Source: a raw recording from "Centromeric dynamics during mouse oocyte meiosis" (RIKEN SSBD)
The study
The project holds confocal time-lapses of mouse oocytes in meiosis, concerning SUMO, PIAS ligases, Sgo2 and PP2A at centromeres, and centromeric cohesion. Some oocytes express a dominant-negative (C350S) form of the SUMO ligase PIAS1, alone or fused to CENP-C.

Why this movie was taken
It is one of several recordings of oocytes expressing mNeonGreen-CENP-C without PIAS1(dn). They probably serve as the comparison for the PIAS1(dn) oocytes, but the record does not say so. Green is mNeonGreen-CENP-C; magenta is H2B-mCherry (chromosomes). There is one fluorescence panel and no transmitted light. Each frame is a maximum projection of 10 planes 2.7 µm apart, so depth is lost and objects at different heights can overlap. Scale 0.068 µm per pixel, field 30 µm. There are 44 frames about 20.1 min apart, from 0 to 862.4 min; 26 are missing and black, leaving about 18 usable. Time zero is the first frame, and its meiotic stage is not recorded. No treatment time is given. Images are smoothed, gamma 0.8, with fixed contrast per channel; bleaching is uncorrected. Whole-field jumps are probably microscope re-centring.

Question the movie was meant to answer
How do the chromosomes and the CENP-C signal look and change over time in an oocyte expressing this fusion without PIAS1(dn)?

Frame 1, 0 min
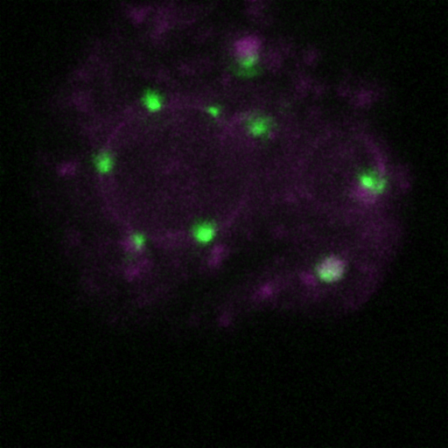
This is a mouse oocyte in meiosis I. Its 20 bivalents, each a pair of homologues joined by crossovers and cohesin, carry centromeres near the chromosome ends. CENP-C sits on centromeric chromatin and helps build the kinetochore that binds spindle microtubules. At anaphase I, separase normally cleaves arm cohesin so that homologues part, while Sgo2 and PP2A protect centromeric cohesin so that sister chromatids stay together until meiosis II. The project asks how SUMO and PIAS ligases bear on this. This oocyte carries CENP-C without PIAS1(dn), so it probably shows what the tag alone allows.

The oocyte appears to be still in prophase arrest, with an intact germinal vesicle. H2B fills a rounded area about 25 µm across, the size of this nucleus, and chromatin is dispersed rather than condensed into bivalents. A thin, faint H2B rim encircles a dim body about 10 µm wide, most likely the nucleolus. Because patches and bright chromocentres still lie throughout the nucleus, this resembles the intermediate chromatin state, in which a rim has formed but most chromatin has not yet gathered around the nucleolus (PMC10380668), rather than a complete "surrounded nucleolus". A shorter second arc near the nuclear edge may mark a smaller nucleolus. CENP-C forms only about nine or ten foci, most on or beside the main rim and others with dense H2B. That is far fewer than 40 homologous centromeres, so many are probably clustered in shared chromocentres, although projection may merge some. No spindle-like arrangement is visible.

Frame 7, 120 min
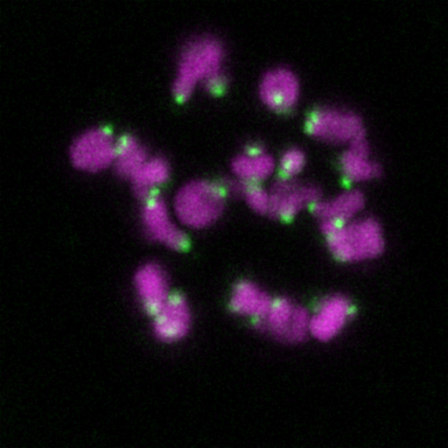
The oocyte has left prophase arrest and entered prometaphase I. The diffuse nuclear H2B and the nucleolar rim persist at 20 min but are gone by 60 min, so the germinal vesicle probably broke down between those times. In a sister oocyte filmed with transmitted light, the same change in H2B came as the nucleolus vanished from view. CDK1-cyclin B activation probably drove this, dismantling the lamina and nucleolus while condensin packed the chromatin. H2B first forms thick, tangled threads, then by 100 min short, dense, largely separate bodies, most likely bivalents.

The shared CENP-C clusters break up in the same window, from about ten foci to more than 30, as the centromeres leave their chromocentres with their own chromosomes. Each focus therefore holds fewer centromeres, and their summed signal does not fall; it appears to rise, though saturated clusters and a nucleus cut by the field edge make the gain uncertain. At 60 min CENP-C also coats the chromosome arms weakly, well above the cytoplasm, and this coat is about a fifth weaker by 120 min. A surplus of the expressed fusion probably reached chromatin outside the centromeres. The bright foci now sit at chromosome ends, and one two-armed body carries one on each tip, as expected for homologues joined along their arms.

From 100 to 120 min bivalents only shift and turn. They remain scattered over about 20 µm, without a metaphase plate, so stable bi-orientation is probably still to come.

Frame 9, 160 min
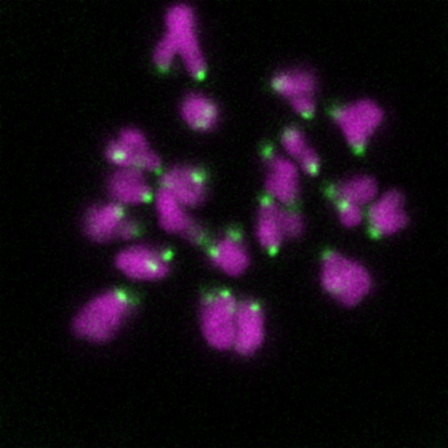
The oocyte is still in prometaphase I, and its bivalents are now clearly individual and turned largely the same way, centromeres inward and arms outward. By 140 min nearly nine in ten outer CENP-C foci lie on the side of their bivalent that faces the group's middle, up from about two in three at 120 min, and this persists at 160 min. The group stays as wide or slightly wider (about 23 µm), so the bivalents are turning rather than congressing.

In other mouse oocytes, chromosomes form a similar arrangement, the prometaphase belt, around the early spindle before it elongates and stretches them (PMC12457643). Kinetochores here are probably gripping a central microtubule mass while arms are pushed outward, but microtubules are unlabelled.

Close to 20 H2B bodies can now be told apart. Many are V- or Y-shaped with a focus on each tip, so homologues remain joined through their arms. Some foci stand slightly off the H2B mass, perhaps because centromeric chromatin is being pulled. A few bivalents have foci at opposite ends, but with no plate this does not establish bi-orientation.

CENP-C is becoming more restricted to centromeres: its weak coat on the arms drops by about a quarter between 120 and 160 min, while the summed signal of the foci holds steady. Bleaching would dim both alike, so the arm-bound pool is probably leaving.

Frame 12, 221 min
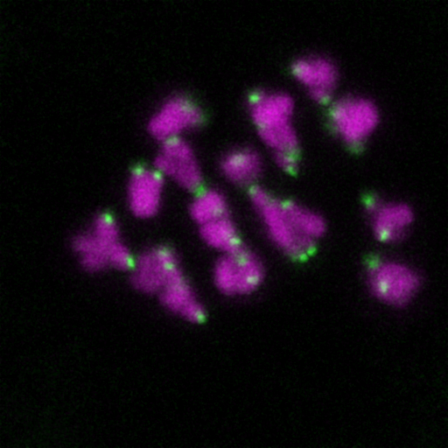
The bivalents are probably coming under bipolar tension, with their homologous centromeres drawn in opposite directions. Where a pair of CENP-C foci can be assigned to one bivalent, most pairs now lie along roughly the same oblique axis, and several central bivalents have stretched into rods or spindles up to about 5 µm long, with a focus at each end. At 160 min the pairs pointed in many directions, so the unlabelled spindle has probably become bipolar along this axis.

Bivalents at the edges still hold their arms outward, but their two foci are now spread along the same axis, as expected for V-shaped bivalents lying on the spindle's surface. At least one compact bivalent keeps both foci at one end, so orientation is incomplete.

Homologues remain joined, consistent with intact arm cohesion. The group is more compact in one direction (about 18 instead of 24 µm), yet no plate has formed. CENP-C persists at chromosome ends.

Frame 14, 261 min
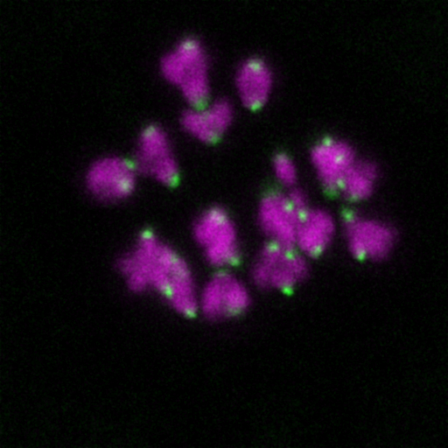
The bivalents keep their common orientation but show little further stretching, so bipolar pull has been maintained rather than clearly increased. Most CENP-C pairs that can be assigned to one bivalent still share a single axis about as tightly as at 221 min, and several compact bivalents carry a focus at each end, about 2.7–4 µm apart. The typical pair spans about 3 µm, the same as at 221 min. At least one rounded bivalent at the edge still holds both foci on its inner side, only about 1.4 µm apart, so not every bivalent is under visible opposed pull. Whether it is the compact one seen at 221 min cannot be told, because individual bivalents cannot be followed across this gap.

The shared axis has turned by roughly 10–20°, probably because the unlabelled spindle or the whole oocyte rotated.

Alignment lags behind orientation: the bivalents still spread over about 18 µm along this axis, with a gap near the middle of the group and no metaphase plate. Kinetochore attachments may still be maturing, as in the slow prometaphase of other mouse oocytes. Homologues remain joined, so arm cohesion appears to withstand the pull, and CENP-C stays at the centromeric ends.

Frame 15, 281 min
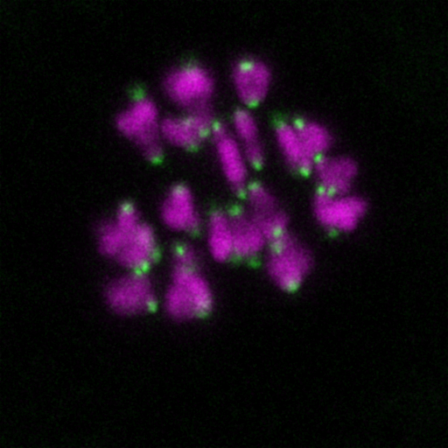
The bivalents remain in prometaphase I, with opposed pulling now clearest in the middle of the group, where the 261 min gap has partly filled. Two slender bivalents lie there side by side, about 3.5 and 4.9 µm between their end CENP-C foci. They probably slid inward or emerged from the overlapping cluster beside them, though 20 min is too long to trace which.

Pulling forces probably act on both homologous centromeres: several bivalents taper toward their foci, as if centromere-proximal chromatin is being drawn out. Most assignable pairs still share the earlier axis and span about 2.6–4.9 µm, so tension has risen only modestly, if at all, and unevenly.

The group has tightened slightly, from about 19 to 17 µm along this axis, but bivalents remain in several tiers without a plate, so congression is still incomplete. Homologues remain joined. The closely paired foci between neighbouring bodies may be sister centromeres or centromeres of adjacent bivalents. CENP-C shows no clear loss.

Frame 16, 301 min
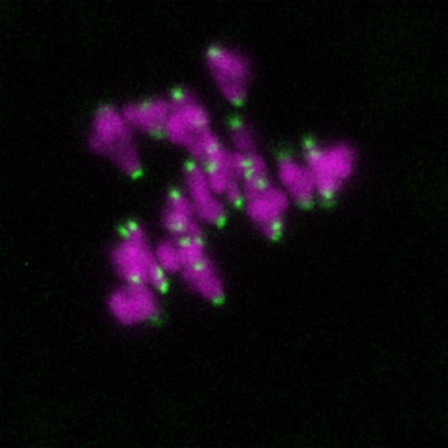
Tension across the bivalents has probably become stronger and more uniform, and congression is advancing but unfinished. Most assignable homologous CENP-C pairs now span about 3.0–4.8 µm along one shared axis, and the shorter pairs of 281 min, about 2.5–3 µm, are fewer. Kinetochores probably hold firmer attachments to opposite poles of the unlabelled spindle. The axis has tilted only slightly.

Elongated bivalents now lie side by side and overlap through the middle of the group, where open space separated tiers before. Their centres span roughly 11 µm along the axis, down from about 13.5 µm, although individual bivalents cannot be followed through this rearrangement. At least one outlying bivalent has a focus at each end yet sits well off the middle, so apparent bi-orientation here does not require alignment.

No plate has formed. Homologues remain joined, consistent with intact arm cohesion. Closely spaced foci at some bivalent tips, about 0.6–0.8 µm apart, could be sister centromeres or overlapping neighbours. CENP-C persists without clear loss.

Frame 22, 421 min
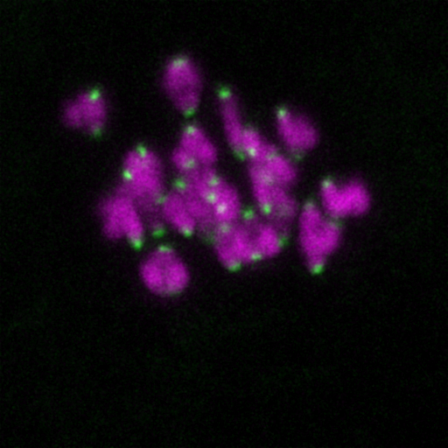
The oocyte remains in prometaphase I, with most bivalents probably bi-oriented but congression little advanced. After a two-hour gap, nearly all assignable homologous CENP-C pairs share one axis, turned roughly 15° from 301 min, probably because the spindle or oocyte rotated. Pairs span about 2.5–4.3 µm, typically about 1 µm less than before, so the tension increase inferred at 301 min was not clearly sustained, unless the spindle has tilted in depth.

Bivalent centres still spread over about 12 µm along this axis. Most crowd the middle, but outlying bivalents on either side have foci at opposite ends, again showing orientation without alignment. Their kinetochores may receive unequal poleward pull or too little chromosome-arm ejection force. Edge bivalents still point arms outward, consistent with a spindle at the centre.

A sister oocyte expressing the same fusion had its bivalents side by side in a narrow plate-like array about 4 h after germinal vesicle breakdown. This one, more than 6 h after, is slow by comparison, so the tag alone does not explain the lag; expression level, oocyte quality or imaging stress could contribute. Homologues remain joined, showing no anaphase I. CENP-C persists at centromeres; foci are slightly dimmer, which may reflect bleaching or depth.

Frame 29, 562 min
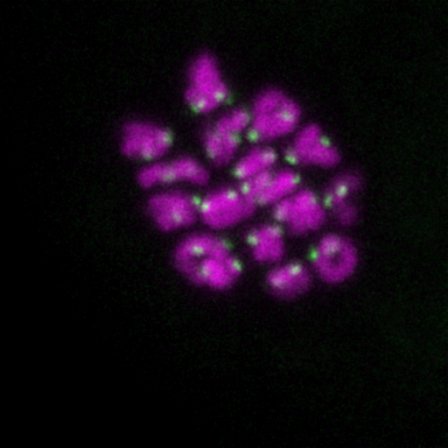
The oocyte most likely remains in meiosis I, with its spindle tipped so that the bivalents are now viewed nearer to pole-on. After a gap of over two hours, the bivalents lie side by side in an oval array about 13 by 17 µm, narrower along the direction the centromere pairs share, so the tip is probably only partial. Edge bivalents on several sides point their arms outward with their CENP-C foci inward, as expected around a central spindle.

Assignable homologous foci still share one oblique axis, turned far from that at 421 min, but most span only about 1.3–2.6 µm instead of 2.5–4.3 µm. The common direction suggests foreshortening by tilt; weaker kinetochore pulling could also shorten pairs, and the projection cannot separate the two. A few central rods still show foci about 2.4–3.6 µm apart at opposite ends.

Congression may have improved, but depth is lost, so a plate cannot be confirmed. Ring-shaped bodies, probably bivalents with two crossovers, argue that homologues remain joined and anaphase I has not occurred. CENP-C stays at centromeres.

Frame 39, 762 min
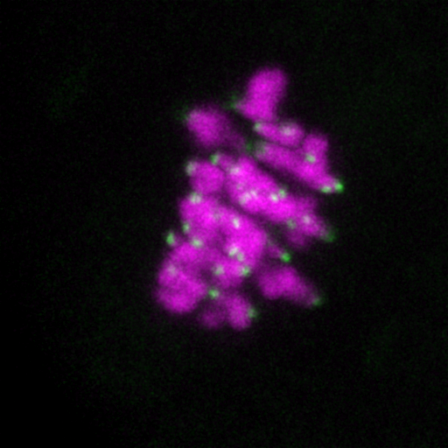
The oocyte has drawn most bivalents into a metaphase-I-like plate but has not entered anaphase I. At 602 min many homologous centromeres form two facing CENP-C rows about 5 µm apart, with chromosome arms between them, as expected when kinetochores pull toward opposite poles. The group now measures about 12 µm along this axis, against 14–15 µm at 421 min. This side-on view supports spindle tilt, rather than weak pulling, as the main cause of the short pairs at 562 min.

Congression is incomplete: a few bivalents sit outside the rows at 602 and 622 min. The rows already lose their order by 622 min, and by 762 min the common axis has turned obliquely with bivalents staggered. The group as a whole does not widen again, so neighbours shift past one another within a band of constant width; tilt could also blur the rows. Several bivalents are drawn into rods up to about 6 µm long, one with a thin chromatin strand ending at a CENP-C focus, so tension persists.

No two chromosome sets have separated, so arm cohesion probably still holds. Two sister oocytes with the same fusion parted their homologues within about 7.5 h of recordings that began after germinal vesicle breakdown, so this one is late and neither tag nor filming is enough to explain it. Poorly attached bivalents may be sustaining the spindle checkpoint and restraining separase. CENP-C remains centromeric.

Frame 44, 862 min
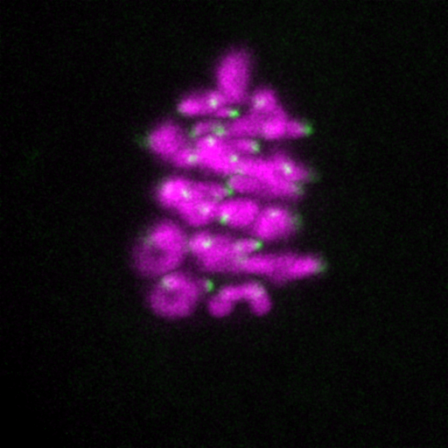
The oocyte ends the recording still in meiosis I, with its bivalents under opposed pull but staggered along the spindle axis. The shared CENP-C axis has turned by roughly 20°, mostly by 842 min, probably because the spindle or oocyte rotated. Bivalent centres still spread over roughly 8 µm along it, and many CENP-C foci lie mid-array where tiers meet, so the two facing rows of 602 min have not re-formed. Yet the group is no wider along the axis than it was then (about 12 µm), so the bivalents keep near the middle while losing their register with one another.

Two ring-shaped bodies, about 3 µm across, and a U-shaped one with its arms pointing outward are now distinct, and one rod spans about 5.5 µm between its end foci. These forms fit homologues still joined by crossovers and arm cohesion, and no two chromosome sets have parted. The H2B signal has risen by about a quarter since 762 min, probably from continued loading of the tagged histone or closer overlap. The checkpoint may still be restraining separase. A sister oocyte with the same fusion also failed to divide in a recording of this length although its bivalents were better aligned, so stagger need not be the cause. CENP-C remains centromeric. Anaphase I was not seen by 862 min, roughly 13.5–14 h after probable germinal vesicle breakdown, so this oocyte cannot show how sister centromeres behave afterward.

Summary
In meiosis I, kinetochores built on CENP-C chromatin pull homologous centromeres toward opposite spindle poles, while crossovers and arm cohesin resist until separase acts. At 0 min this oocyte was in prophase arrest, with its centromeres clustered into about ten CENP-C foci, most on or beside the nucleolar rim. The germinal vesicle probably broke down between 20 and 60 min, and the chromatin condensed into bivalents as the clusters dispersed. By 140–160 min peripheral bivalents turned centromeres inward, probably around a growing, unlabelled spindle. By 221 min most homologous foci shared one axis, indicating bipolar pull, but alignment lagged through 421 min. At 562 min the spindle was probably tipped toward pole-on. Two facing CENP-C rows, a metaphase-like plate, appeared at 602 min. Their order was already fading at 622 min and bivalents were staggered at 762 and 862 min, although the group stayed about 12 µm wide along the spindle axis. Homologues never parted into two sets in the available frames, which fits continuing arm cohesion and probably restrained separase.

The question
The movie answers this partly. CENP-C stays at centromeres throughout: clustered foci at 0 min, foci at chromosome ends by 100–120 min, and foci at opposite ends of many bivalents from 221 min to 862 min. It is not only centromeric at first: from 60 min it also coats the arms weakly, and this coat loses more than half its strength by 281 min. It falls even while the foci hold steady (120–160 min), so bleaching alone does not explain it. The summed signal of the foci falls by about a third from 120 to 862 min, and sister oocytes also dim, but bleaching and depth prevent calling this CENP-C loss. Chromosomes change from dispersed chromatin to individual bivalents (160 min), then to stretched, incompletely aligned ones (281, 602, 862 min). Anaphase I is not seen, so sister centromere protection and meiosis II remain untested. Of three sister oocytes with the same fusion, two parted their homologues and one did not, so the tag permits anaphase I and this oocyte should not stand for the group. With 26 missing frames and no untagged oocyte, the movie cannot show what is normal.

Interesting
1. Bivalents bi-orient without keeping in register, and anaphase is absent roughly 13.5 h after probable breakdown. Unstable attachments may sustain the checkpoint. Yet one sister oocyte had staggered bivalents at 361 min, no more than 80 min before two sets were seen, and another stayed better aligned without dividing by 873 min, so stagger may not be what blocks division. I am confident of the staggering, much less of its cause. Test with untagged, low-light controls, Mad2 and cold-stable microtubule staining, and an Mps1 inhibitor.

2. Bivalents stretch unequally: some reach 5.5–6 µm, one with a thin strand ending at CENP-C (762 min), while rings stay near 3 µm (862 min). Crossover number or position may set their stiffness. This is moderately likely, since tilt also changes apparent length. Test by measuring pair distances in 3D with MLH1-based crossover maps.

3. The shared centromere axis turns repeatedly, notably by 421, 562 and 862 min. The spindle may rotate, or the whole oocyte may; I cannot tell which. Test with tubulin and cortical markers, then actin inhibition.

